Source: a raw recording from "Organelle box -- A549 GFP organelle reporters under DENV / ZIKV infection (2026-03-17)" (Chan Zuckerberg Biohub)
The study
A collection of live A549 human lung adenocarcinoma cells, each well carrying one GFP-tagged organelle marker (NPM1, H2BC21, ACTB, SLC3A2 or G3BP1), imaged in 3D every 6 h with dengue virus, Zika virus or no virus, so that organelles and cell shape can be compared between conditions.

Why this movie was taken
It is one of nine Zika fields with the H2BC21 marker, all from well D2; fields may overlap and are not independent replicates. Nobody chose it for what it shows, and it may be uneventful. Left: GFP-H2BC21, marking chromatin (archive's maximum projection, which may miss part of the cells' depth; gamma 0.7, brightest parts can saturate). Right: label-free phase, one plane, reconstructed from brightfield. Spinning-disk confocal, 0.353 µm per pixel. Five frames, at 0, 6, 12, 18 and 24 h after the first; filming began a few hours after virus was added, dose not given. No channel reports which cells are infected. Cells can move, divide or detach unseen between frames. Bleaching, drift and focus are uncorrected.

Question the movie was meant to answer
Over 24 h in a Zika-exposed well, do the cells' number, shape, nuclei or chromatin change, and if so, how and when? Attributing any change to the virus would need the uninfected fields.

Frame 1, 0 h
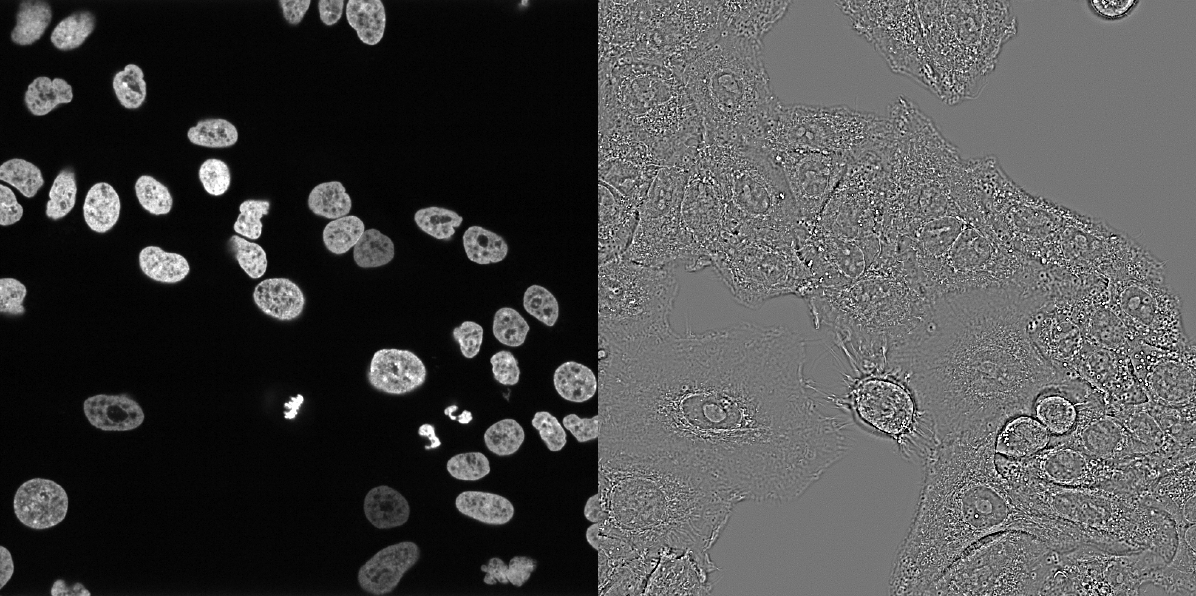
A549 cells are lung adenocarcinoma epithelial cells that spread flat, join into sheets and keep dividing. GFP-H2BC21 is a core histone packed into nucleosomes, so it reports where DNA is and how tightly it is compacted. Zika is an RNA virus that replicates on ER membranes in the cytoplasm, so any effect on chromatin would be indirect, through stress, cell-cycle arrest or death. In other work, Zika's killing of A549 cells is slow and held back by the interferon response: after a low dose, normal cells kept their confluence for six days, while cells lacking the RNA sensor RIG-I died from about day four [PMC7349056]. The movie asks whether number, shape or chromatin change over 24 h.

A few hours after exposure, the culture looks healthy and is proliferating. Most cells are in interphase: their smooth oval nuclei hold textured chromatin around dark holes, the histone-poor nucleoli. The cells form a spread sheet with open gaps, leaving room to grow. One cell has rounded up on retraction fibres with its chromosomes condensed into a compact plate, probably metaphase seen edge-on. Nearby, two small round cells side by side each hold a compact, curved chromatin mass, as sister cells do in telophase. A few nuclei are lobed, and one near the bottom is strikingly ragged, perhaps from an earlier faulty division. Histone signal also varies between cells, probably through reporter expression. Nothing here shows who is infected.

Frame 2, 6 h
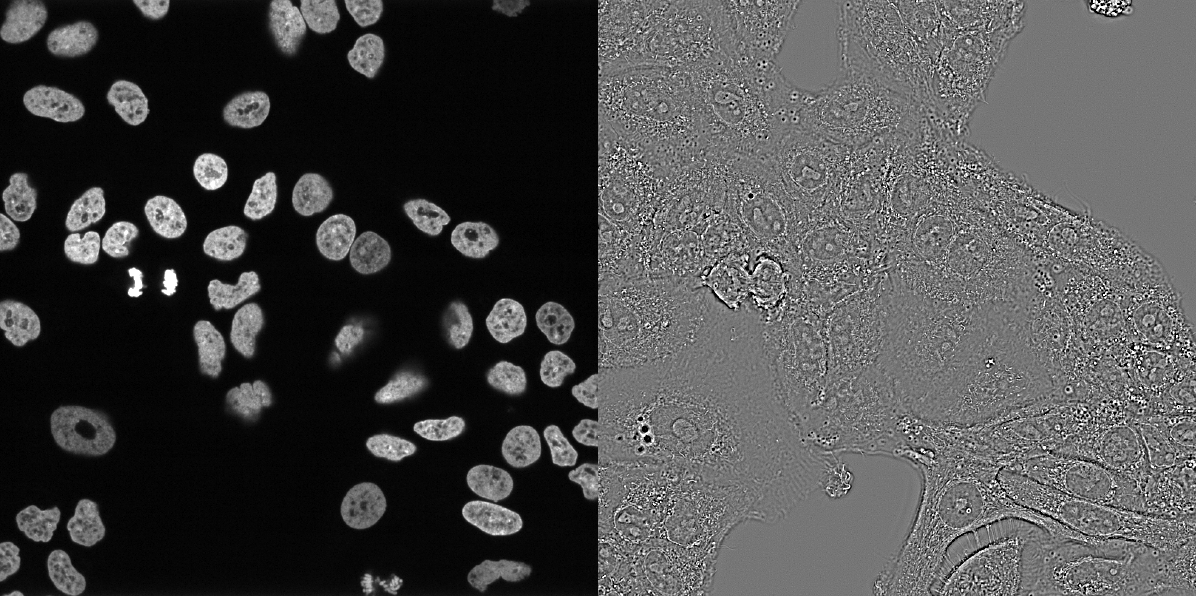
The culture is still growing: cells keep entering and completing mitosis, and the sheet is closing its gaps. Two divisions are caught. On the left side, a cell has split its chromosomes into two facing, parallel sets, and its body is pinching between them, so it is in late anaphase or telophase. At the bottom edge a second cell, with weaker histone signal, holds two facing sets of finger-like chromosome arms, so it is in anaphase too; some chromatin still trails between the sets, perhaps lagging chromosomes. The metaphase and telophase cells seen at 0 h have no condensed counterparts in place, and paired interphase nuclei now lie near both sites. These are probably their daughters, with chromatin decondensed, though six hours is too long to trace them surely. Other adjacent, notched pairs fit recent divisions. Visible nuclei rise from roughly 47 to 56, some perhaps by migration.

The rounded cell at the top edge is now granular with dim histone signal spread through its body, probably dead. One large spread cell has gained dark vesicles, too little to call a Zika effect; its nucleus has enlarged from about 230 to 320 µm². Most interphase nuclei keep normal chromatin texture and nucleoli.

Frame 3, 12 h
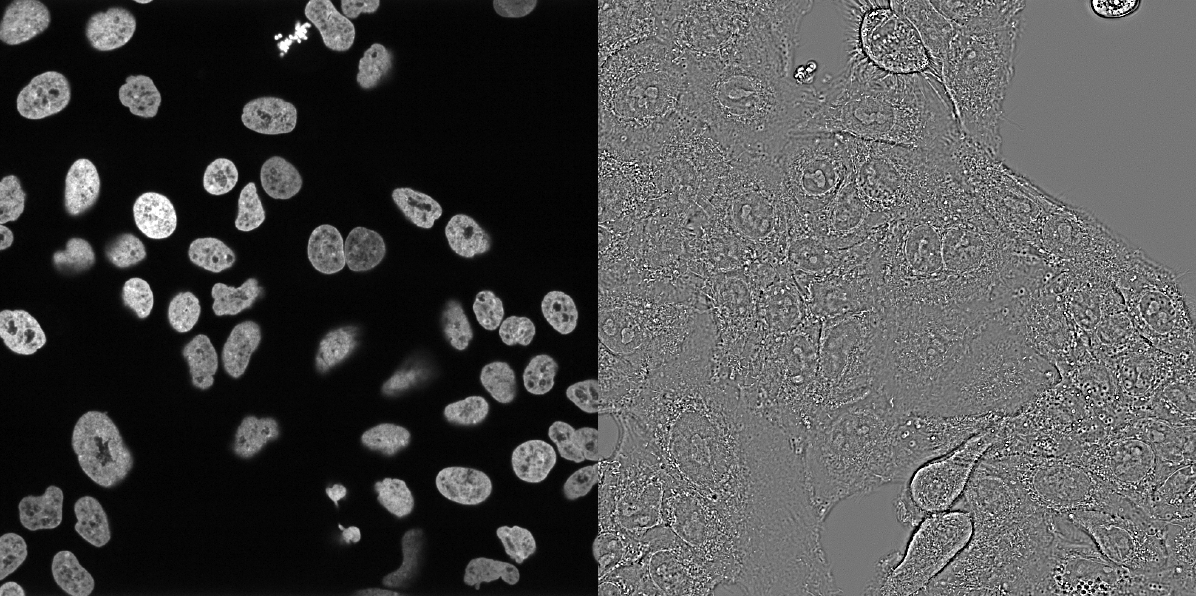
The cells are still cycling, and the division caught on the left at 6 h has probably finished: two small, smooth nuclei of nearly equal histone content now lie where the separating chromosomes were, their chromatin decondensed and its interphase texture restored. Another cell, at the top, has rounded up on retraction fibres with its chromosomes condensed but scattered, as in prometaphase, before alignment. Near the lower gap, two thickened, adjoining cells each hold a small, compact chromatin mass. The masses match in size, about 43 µm² each, and in histone content, and each draws out a thin tail toward the other. The cells are therefore probably sisters in telophase, and the tails look like a stretched chromatin bridge, as forms when chromosomes fail to part cleanly; pyknosis would not readily produce such a matched, facing pair.

Roughly 60 nuclei are visible, slightly more than before, with no wave of loss. The large spread cell's nucleus has grown again, from about 320 to 415 µm², and its total histone signal has more than doubled since 6 h, so it may be replicating its DNA ahead of mitosis, though a change of height or focus could add to this. Its smooth nucleolar hole has become ragged, and its dark vesicles are no longer visible, so they were not a lasting change. The rounded body at the top edge is smoother and a little brighter, but histone signal still fills it from edge to edge instead of marking a separate nucleus, so it still looks dead, if it is the same cell. No chromatin change is widespread.

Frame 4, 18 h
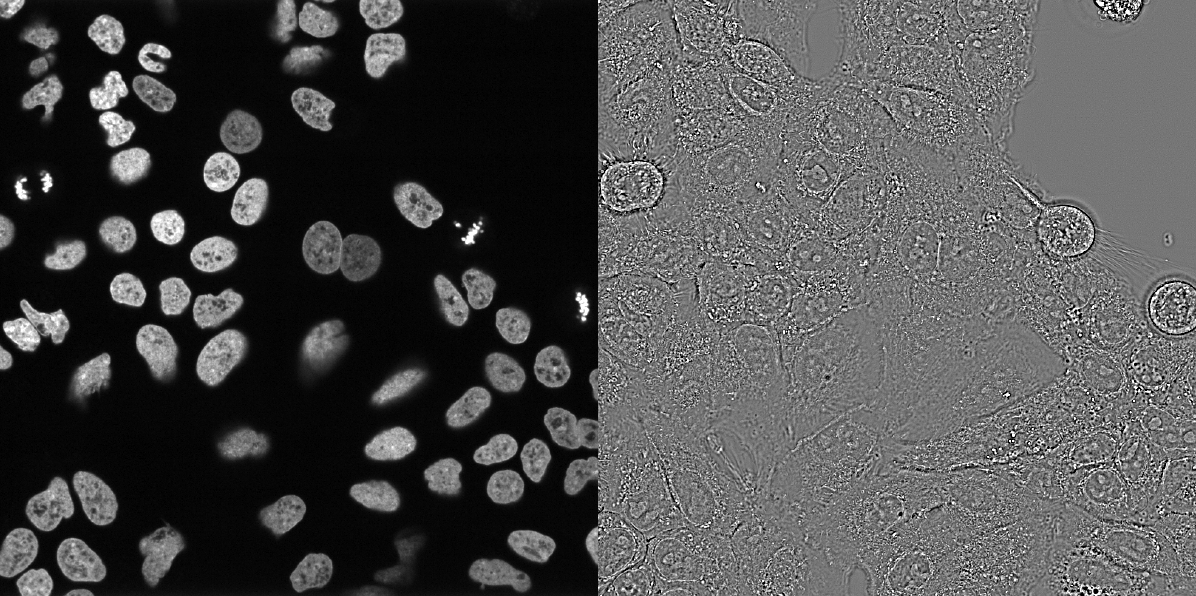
The culture is still dividing. Three cells are caught in mitosis, the most in any frame so far: one at the left edge has pulled its chromosomes into two sets (anaphase), and two rounded cells on the right hold scattered chromosomes (prometaphase, with one group still well away from the rest) and an edge-on plate (metaphase). Spindles are therefore still assembling and separating chromosomes, which argues against a general cell-cycle block. The large spread cell has probably divided as well: its giant nucleus is gone, and two new ragged nuclei, each with a little under half its histone signal, lie on either side of its old site.

The two tailed masses near the lower gap are gone. Two ordinary, similar nuclei in flat cells now lie nearby and the gap has almost filled, so those sisters probably completed mitosis. At left, where one bright nucleus lay, a bright pair now sits, one member with long arms; probably a division with distorted nuclear reassembly. More nuclei are now misshapen: at upper left a second bright, coarse-textured pair is lobed, and neighbours are horseshoe-shaped or drawn into a tail. The coarse pair fits recent mitotic exit, but pressure from crowding or cytoplasm could also bend nuclei.

Visible nuclei reach roughly 70. The top-edge rounded body is granular and nearly histone-dark, as expected of a dead cell losing its chromatin. One lower-right cell keeps dark vesicles around its nucleus, but its chromatin looks normal. No chromatin collapse or cell loss is widespread.

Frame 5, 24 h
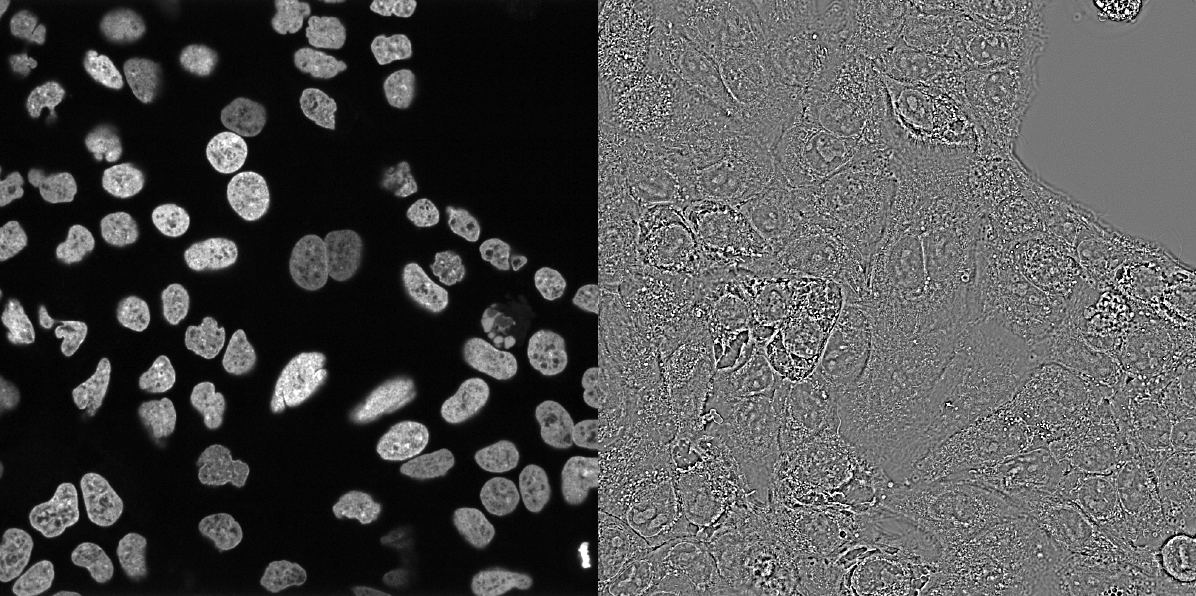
A change in cell state now appears while growth continues. Scattered cells, including a tight cluster left of centre, have become thick and granular with sharp, retracted borders, at sites mostly flat at 18 h. Strongly granular texture rises from about 3% of the cell-covered area, its level in every earlier frame, to about 9%. The cluster includes two smooth oval nuclei that are probably the daughters of the left-hand 6 h division, and a lobed one whose cell was already a neighbour then, with a bent nucleus. Nuclear shape is changing more gradually: markedly indented nuclei are only slightly commoner than at 18 h, and their chromatin keeps its texture and is not collapsed. Swollen or rearranged cytoplasm, or cell contraction, may be indenting some of them. In other human cells Zika gathers remodelled ER into a compartment beside the nucleus [PMC13517270], which might press on it, but crowding or general stress could do the same.

On the right, one cell has shrunk to a dark, granular body, with dim histone signal spread around a few compact chromatin globules, probably apoptosis.

All three mitoses from 18 h are gone from their sites, where interphase nuclei now lie; near the former prometaphase one nucleus has a micronucleus beside it, perhaps a missegregated chromosome. A new edge-on metaphase plate sits at lower right, and roughly 75 nuclei are visible. Thus by 24 h the granular change is patchy and death rare; nothing in this field ties either to Zika.

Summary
A549 cells grow as a flat epithelial sheet. To divide, each cell rounds up, compacts its chromatin into chromosomes, separates them, then respreads while its daughters' nuclei decondense. GFP-H2BC21 follows that cycle. At 0 h most nuclei were in interphase, beside a metaphase plate and a probable telophase pair. Two cells were separating chromosomes at 6 h, and two small interphase nuclei, probably daughters of the left-hand one, lay there at 12 h. A prometaphase cell and a probable telophase pair with facing chromatin tails were present at 12 h, three mitotic cells at 18 h, and a new metaphase plate at 24 h. One large spread cell's nucleus grew from about 230 to 415 µm² by 12 h, and two nuclei of nearly equal histone content had probably replaced it by 18 h. Visible nuclei rose from about 47 to 56, 60, 70 and 75, and the sheet filled most of its gaps, mainly by division and spreading, though migration may have contributed. Between 18 and 24 h, scattered cells became thick and granular, and one cell took on a probable apoptotic form. Most chromatin kept its normal texture.

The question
The movie answers it partly. Cell number changed clearly: visible nuclei rose about 1.6-fold across the five frames, with no wave of loss. Chromatin changed mainly through mitosis; the main exception is one shrunken cell with compact globules at 24 h. Cell shape changed late and in patches: strongly granular texture stayed near 3% of cell area until 18 h, then reached about 9%. Markedly indented nuclei became commoner more gradually, and many were present by 18 h. These counts are approximate, and six-hour gaps prevent secure tracking of most cells. The movie alone cannot say whether Zika caused the late change, because infection is unmarked and crowding increased. Sister fields hint at a link: two other fields of the Zika well also rose at 24 h, from about 4% to 6%, while two uninfected fields stayed at 2 to 3%, one of them about as crowded as one of those Zika fields. With one uninfected well and one Zika well compared, this is an association, not proof. Indented nuclei and micronuclei occur in the uninfected fields too, so they are not specific to Zika.

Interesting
1. The granular cells at 24 h include a tight cluster left of centre. Two of its nuclei are probably sisters from the 6 h division, but a third belongs to an older neighbour, so shared ancestry does not explain the whole cluster. Locally spreading infection or a crowded patch remain guesses. Staining for Zika envelope protein or double-stranded RNA, with density-matched uninfected fields, would test this.

2. Mitosis may sometimes be faulty. Chromatin trails between separating sets at 6 h, facing tails at 12 h suggest a bridge, the misshapen bright pair at left at 18 h still has distorted nuclei at its site at 24 h, and a micronucleus lies near the 18 h prometaphase site. My confidence is moderate. A ragged nucleus at 0 h suggests that some errors predate filming, and uninfected A549 cells here also carry micronuclei. Imaging every few minutes, with centromere and lamin markers in infected and uninfected cells, would test for missegregation.

3. Two touching nuclei near the centre apparently persist from 0 to 24 h and enlarge from about 160 to 200 and 220 µm², with no mitosis caught. They may belong to a binucleate cell or to slow-cycling neighbours. Their unequal histone signal and a phase line between them at 18 h favour neighbours, with moderate confidence. Membrane, DNA-content and FUCCI markers would decide.

